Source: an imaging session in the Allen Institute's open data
# A motor cortex neuron that at first fired too late to earn its water, and a circuit that switched on trial 90

A mouse was given a water port that moved toward its mouth whenever one neuron in its motor cortex lit up. The port arrived on all 133 completed trials, which looks like mastery. Yet for the first twelve minutes the neuron contributed little. It burst as the water came, when the port had all but finished its journey, and noise in the measurement did most of the pushing. Meanwhile six of its neighbours marked the port's approach in an orderly sequence.

On trial 90, with no change in the rules, the neuron's bursts doubled, one of the most dependable neighbours fell silent, and the port began to arrive a third sooner. On the same trial a slight shift of the brain that had accompanied the port's arrival all but vanished, a sign that the mouse was moving differently. The session shows how abruptly motor cortex cells can change their output. It leaves open whether the mouse had learned something or had slipped into a different state.

## The circuit and the task

The upper layers of motor cortex combine input from sensory cortex, frontal cortex and thalamus, and excite the deeper neurons that command movement. Seventeen cells, picked by the experimenter, were followed 125 µm below the surface of primary motor cortex, near the top of layer 2/3, in a five-month-old female mouse. She carried the red calcium indicator jRGECO1a under the Thy1 promoter, so the cells were probably excitatory. Their fluorescence was sampled about 19 times a second. Activity is given here as the percentage rise above resting brightness, which lags spiking and outlasts it.

One cell, the conditioned neuron, controlled the port. Each trial began with the port withdrawing and a tone sounding. Whenever the cell's brightness exceeded a threshold, the port stepped forward, faster for brighter signals. Nine steps covered the 6 mm to the drinking position, and a lick then released water. Ten seconds were allowed. The task ran for 18 minutes with a fixed threshold, after a 90-second recording with no task. How much training this mouse had had is not recorded.

In other mice performing this task, the conditioned neuron's activity roughly doubles within 40 trials, brief bursts carry the port most of the way, and most neighbours change little (Daie and colleagues, bioRxiv, 2026). Here the doubling came much later and all at once, and several neighbours changed too. "Early" below means trials 1 to 89 and "late" means trials 90 to 133.

## At first the conditioned neuron accompanied the reward more than it caused it

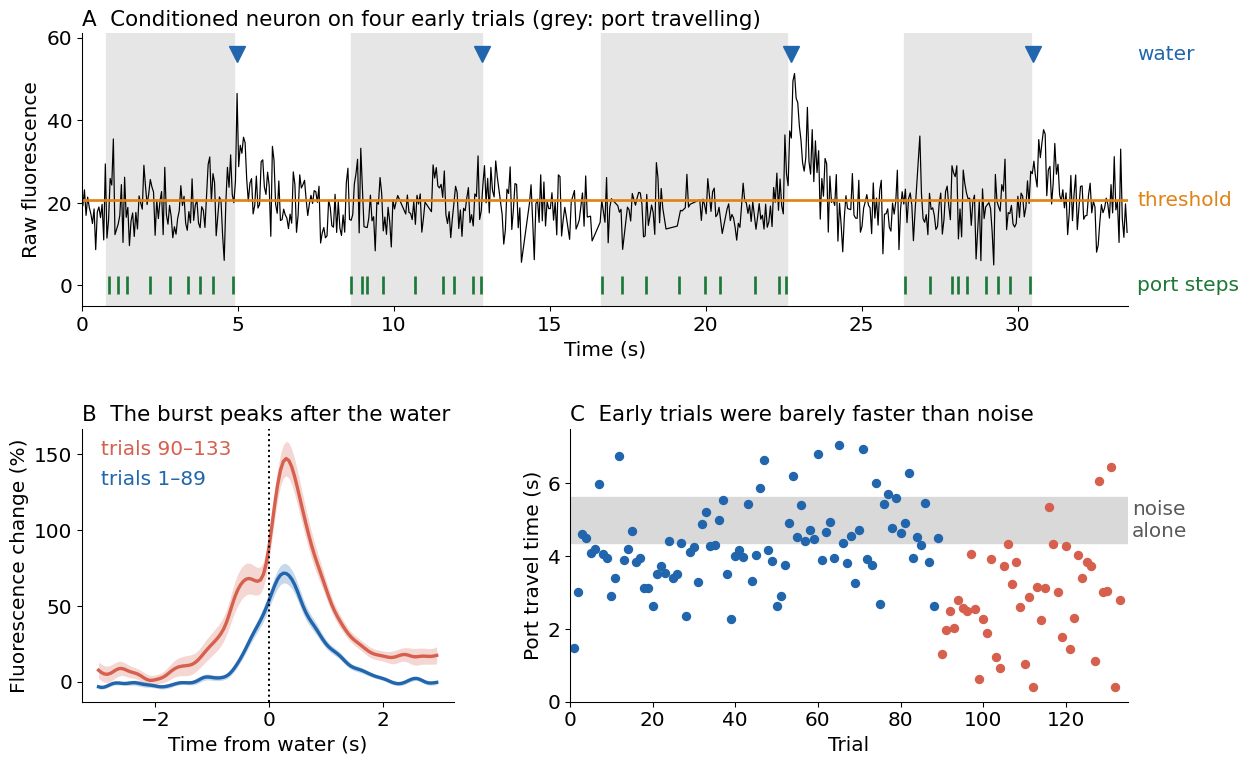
On early trials the conditioned neuron was nearly silent while the port travelled, averaging 3% above rest. It barely responded to the tone. Its average burst reached half height 0.2 s before the water and peaked at about 70% a quarter of a second after it. Of 50 large bursts, 49 fell within about a second and a half of the reward. Because the port followed the cell with a delay of 0.1 to 0.3 s, such bursts could hurry only the last steps.

The port moved anyway. The threshold lay just 15% above the cell's resting brightness, while frame-to-frame noise was about 28%, so more than a quarter of quiet frames crossed it. A model of the port controller, given the cell's real signal, reproduced the real travel times with a median error of 0.2 s. Given only the cell's quiet frames in random order, it still delivered the port every time, in a median of 4.9 s (the grey band in panel C shows the middle half of these runs). The real early median was 4.2 s. Travel even slowed a little, from 3.9 s in the first 30 trials to 4.6 s in trials 61 to 89.

A cell that drives the port will tend to be active near arrival by construction, but that is not the whole explanation. On 56 early trials no burst came in time to push the port, and on 31 of those a burst followed. Nor was this simply a licking cell. It ignored the first licks at the approaching port, and it was back at rest two seconds after the water, when the tongue was still working seven times a second.

The cell probably takes part in some brief act at the start of drinking, such as meeting the spout or adjusting posture. With water guaranteed, the mouse had little reason to recruit it sooner.

## Six neighbours marked the port's approach in sequence

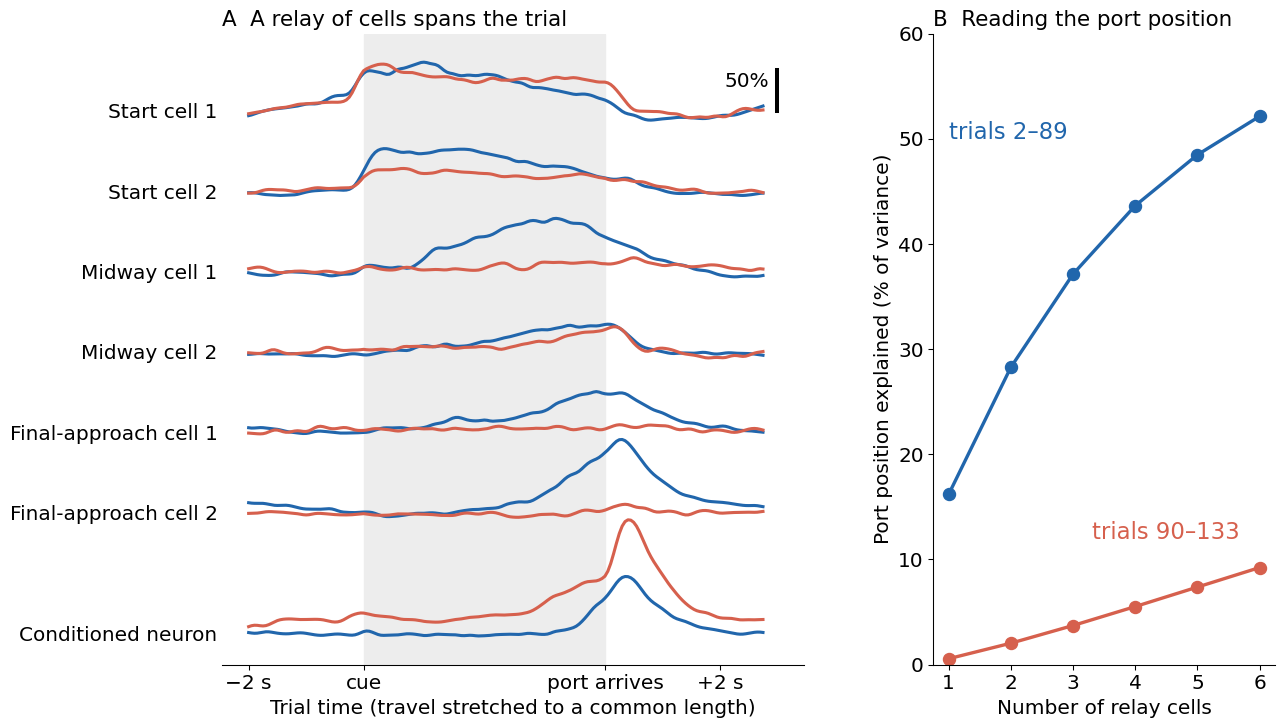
Seven of the 17 cells, including the conditioned neuron, followed the early trials strongly. Their average signals swung by 37 to 91%, well beyond what time-shifted traces produced. The other ten swung by 16% or less, little enough that the surrounding mesh of axons and dendrites could account for it.

The six active neighbours formed a relay, in the sense that they rose in turn, with much overlap (blue curves; red shows the late trials). Two start cells switched on within about a quarter of a second of the port's withdrawal, stayed on for seconds and faded as it came close. One of them was already climbing before the trial began. One midway cell peaked 1.2 s before the water, and the other climbed to a plateau over the last 0.7 s. Two final-approach cells peaked 0.25 s before and 0.2 s after it. The conditioned neuron was the last to rise. All were near rest during the later part of drinking, so these cells were concerned with getting to the water much more than with consuming it.

A handful of cells was enough to tell roughly where the port was. On held-out early trials, one relay cell explained on average 16% of the variance in port position, three explained 37% and all six explained 52%, with a typical error of 0.8 mm against 1.2 mm for guessing. The ten weak cells together explained 8%, little but more than chance.

It does not follow that these cells measure distance. Elapsed time alone explained 75% of the variance in position, and position did not describe any of the six reliably better than time did. The final-approach cells were also more active on trials with more licks before arrival (rank correlations of about 0.4), although for the stronger cell this could simply reflect the port lingering within reach. The likeliest source of the sequence is a routine of waiting, getting ready and reaching with the tongue, paced by the approaching port, whose sound or touch could also contribute. Nothing here shows that one cell drives the next.

## On trial 90 two cells traded places

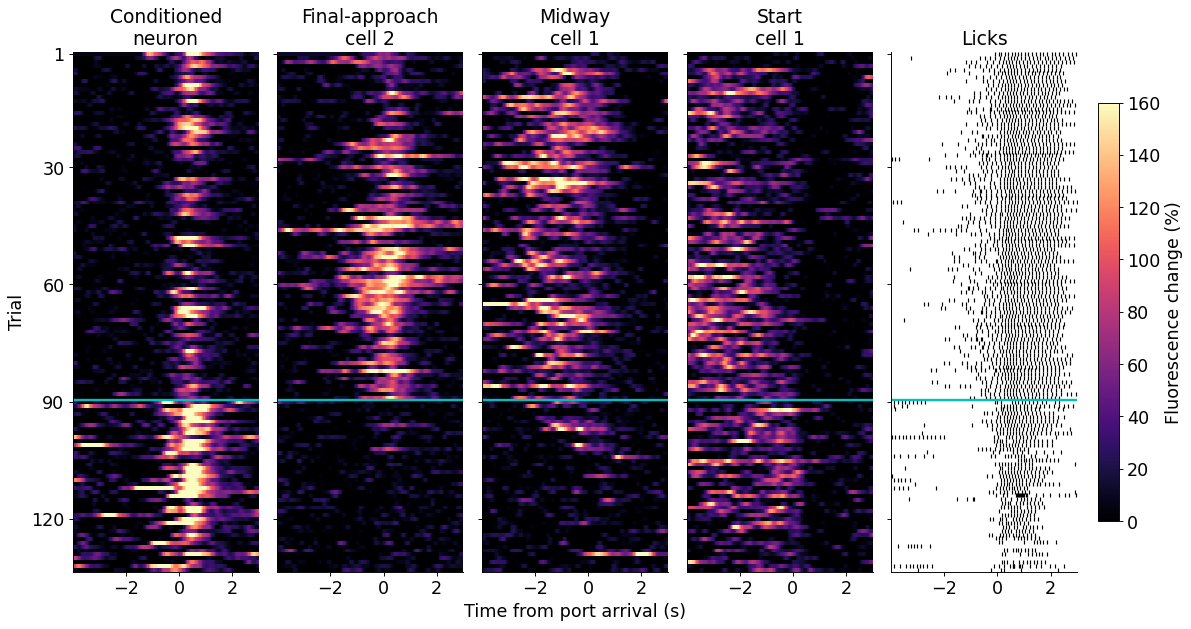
Trial 90 began like the others. Then, about half a second into it, the conditioned neuron fired a large burst and brought the port home in 1.3 s, the fastest trip so far. From then on it behaved differently. Its signal around the reward averaged 40% in the preceding 15 trials and 116% in the following 15. Over the whole early and late periods the values were 47% and 98%. A single step at trial 90 explained 24% of the trial-to-trial variance, against 10% for a steady rise.

The extra activity mattered. A burst came early enough to push the port on 34 of 44 late trials, compared with 33 of 89 early ones, and median travel time fell from 4.2 to 2.8 s.

On the same trial the stronger final-approach cell stopped. It had been active on 76 of 89 early trials, including 28 of the last 30. It was active on 2 of the remaining 44. Shorter trials do not explain this. When the port spent a similar time over its last two steps, the cell averaged 44% before the switch and 3% after it.

Not every cell changed at that moment. One start cell faded gradually through the session, the other final-approach cell weakened around trial 83, and one midway cell around trial 98. The remaining start cell kept its strength, and the remaining midway cell weakened only modestly. The sharp exchange therefore sat inside a slower reorganisation. By the late period the relay said little about the port: the six cells explained 9% of the variance in its position, and only 8% on late trials as slow as the early ones.

Loss of focus is an unlikely cause. The tissue settled less than 1 µm away from its previous depth across the switch, a small fraction of a cell body, and eight mostly quiet cells changed brightness by 5% or less. Five of the six relay cells still produced occasional bursts about as large as their largest early ones. They remained visible and able to fire. The silenced final-approach cell is the exception, since its later bursts reached less than half their former maximum.

## The switch came with a change in movement, and may or may not have been learned

The conditioned neuron's gain was not confined to the time when it counted. Its activity during travel rose from 3% to 29%. But it also rose in the second before the trial, from about zero to about 20%, mostly through bursts on a quarter of the late trials. It showed no clear jump at the tone, and its burst still peaked 0.3 s after the water. Large bursts became twice as frequent, rising from 4.0 to 8.7 a minute, and some now began in the pauses between trials, which had almost never happened before. They still favoured the approach, starting about 14 times a minute while the port travelled and 5 times a minute in the pauses.

Rewards rose from 7.2 a minute to 8.0 in trials 90 to 126, held back partly because each new trial had to wait for the cell to quieten. The mouse then twice ignored the port, which pulled the late average down to 7.5. None of this argues against learning. The mice that learned this task in the study by Daie and colleagues gained about 0.6 rewards a minute, also waited longer between trials, and developed more activity in the local population before the tone.

Her body changed along with the cells. On early trials the brain shifted about 1.2 µm in depth as the port arrived, probably the trace of some repeated movement. That shift dropped to 0.2 µm, and the best dividing point was again trial 90. The shift is unlikely to have produced the silenced cell's signal by carrying it into focus, because the cell stayed dim when the tissue later sat in the same position.

Licking changed later. Licks in the two seconds before arrival fell from 5.1 to 1.1 a trial, but at first only because the port came faster: with the port equally close, she licked about as fast as before. From trial 105 she seldom licked ahead of it at all. Licks during drinking, a very steady 17 per reward early on, fell clearly from about trial 99 and averaged 9 over the last 15 trials. By then the conditioned neuron's signal around the reward had lost two fifths of the strength it had just after the switch.

One otherwise quiet cell joined in at the end. It had been active for 0.2% of the task, then was active for 23% of the minute in which the mouse twice left the port waiting. It had also been active for a 25-second stretch before the task, so it may favour disengagement, though two episodes cannot establish that.

My guess is that on trial 90 this mouse gave up a reach for the spout and adopted another posture or movement that engaged the conditioned neuron. That could have happened spontaneously. Mice in other tasks move abruptly between performance states that last minutes and go with changes in arousal and movement (Hulsey and colleagues, Cell Reports, 2024). Equally, the quick reward on trial 90 could have reinforced a new movement in one shot, and the conditioned neuron did gain far more than any neighbour. Satiety probably explains the closing trials, but it fits the switch less well, since most of the fall in licking came ten or more trials afterwards and the neuron weakened as she lost interest.

## Some cells had partners before the task began

All seven strongly task-related cells also fired during the 90 seconds without a task, so none needed the tone, the moving port or a reward. Pairs that fluctuated together at rest tended to do so in the early trials too, beyond their shared timing within the trial. Across all 136 pairs, the two patterns correlated at 0.37 (p < 0.001 against shuffled cell identities).

Coupling was weak on average, about 0.04 to 0.05, and a few stronger pairs carried much of the resemblance. The conditioned neuron had one close partner, a weakly responding cell with which it correlated at 0.61 at rest and 0.28 in the task, although light spilling between neighbours could contribute. In the task the two midway cells correlated at 0.29 and the two final-approach cells at 0.31, but at rest neither pair was clearly above chance.

The task also brought out an opposition. On early trials when the conditioned neuron fired more, the final-approach cell it later displaced fired less (rank correlation about −0.4, little changed by allowing for the port's speed), whereas at rest the two were unrelated. The switch thus exaggerated an opposition that was already there. Shared inputs or local connections probably bind the partners. The opposition could reflect two alternative ways of meeting the spout, or inhibition between two groups of cells.

## One trial's burst forecast the next trial's speed

The burst that followed the water could not help the trial it ended, but it carried information about the next. In the early period, a larger-than-median burst was followed by a trip of 4.0 s and a smaller one by a trip of 4.5 s. In the late period the figures were 2.5 and 3.4 s. With slow trends removed, the rank correlations were −0.30 and −0.46. Burst size had no clear relation to the preceding trial's speed.

The evidence is modest (p of about 0.03 and 0.02 against shifted trial orders, among several history effects examined). Leftover fluorescence is an unlikely cause in the early period, because bursts had faded before the next tone and the effect lasted two trials. In the late period, activity carrying on through the pause explained part of it. The simplest mechanism is a drive to the cell that waxes and wanes over a few trials. Brief reinforcement of whatever coincided with the water would look much the same.

## A signal that mimicked noradrenaline came from the apparatus

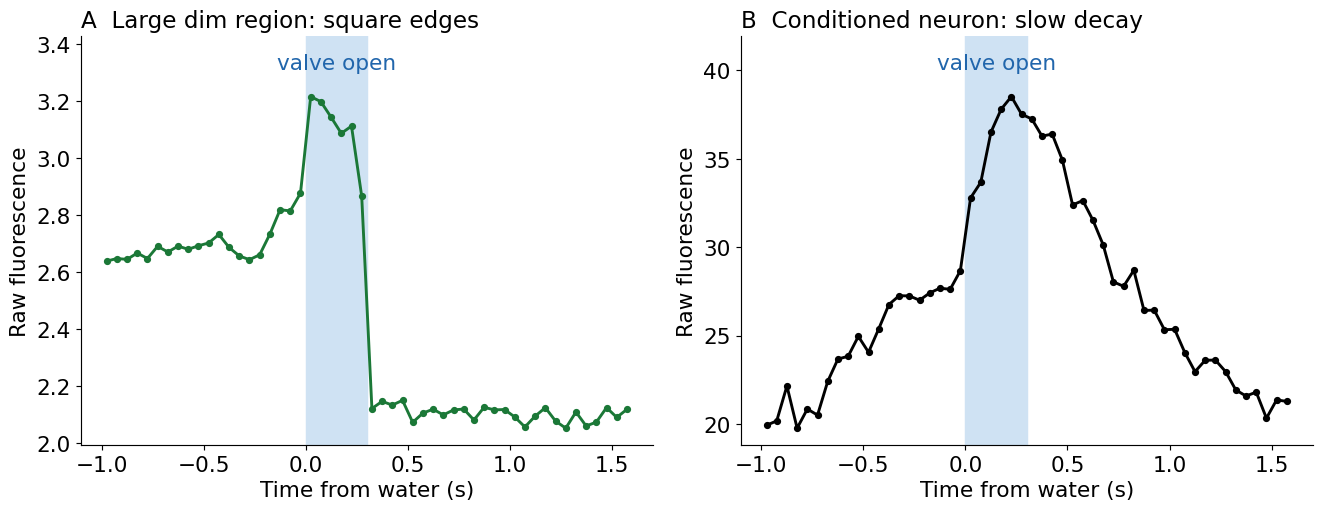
This mouse also carried a genetic handle on noradrenaline neurons and had received a virus at the coordinates of the locus coeruleus, their main source for the cortex. Axons from that nucleus are known to track arousal, so they would be a natural place to look for the cause of the switch. Besides the 17 cells, one large, dim region was recorded, possibly to capture them. Its signal rose at the tone, stayed high during the approach, peaked at the reward and dropped during drinking, much as an arousal signal might.

Its edges give it away. The peak lasted exactly the 0.3 s for which the water valve was open and collapsed within about one frame, with a drop on all 132 rewards. The conditioned neuron's calcium signal took about half a second to fall by half. Square pulses tied to the states of the apparatus explained about three quarters of the region's fluctuation from moment to moment. Stray light or electrical pickup is the probable source. The same pulses would add only 3 to 6% to a cell's signal, far too little to create the relay or the switch. This session gives no usable evidence about noradrenaline.

## What this circuit was doing

In this one mouse, a few upper-layer motor cortex cells divided the wait for water into successive phases, and the neuron given control of the port belonged to the last of them. Its average burst kept that place throughout. What changed, abruptly and apparently along with the animal's movements, was how strongly it and one of its neighbours were recruited. Performance improved while much of the surrounding sequence dissolved. Whether the mouse discovered something on trial 90 or merely fell into a different way of meeting the water, the recording cannot decide.

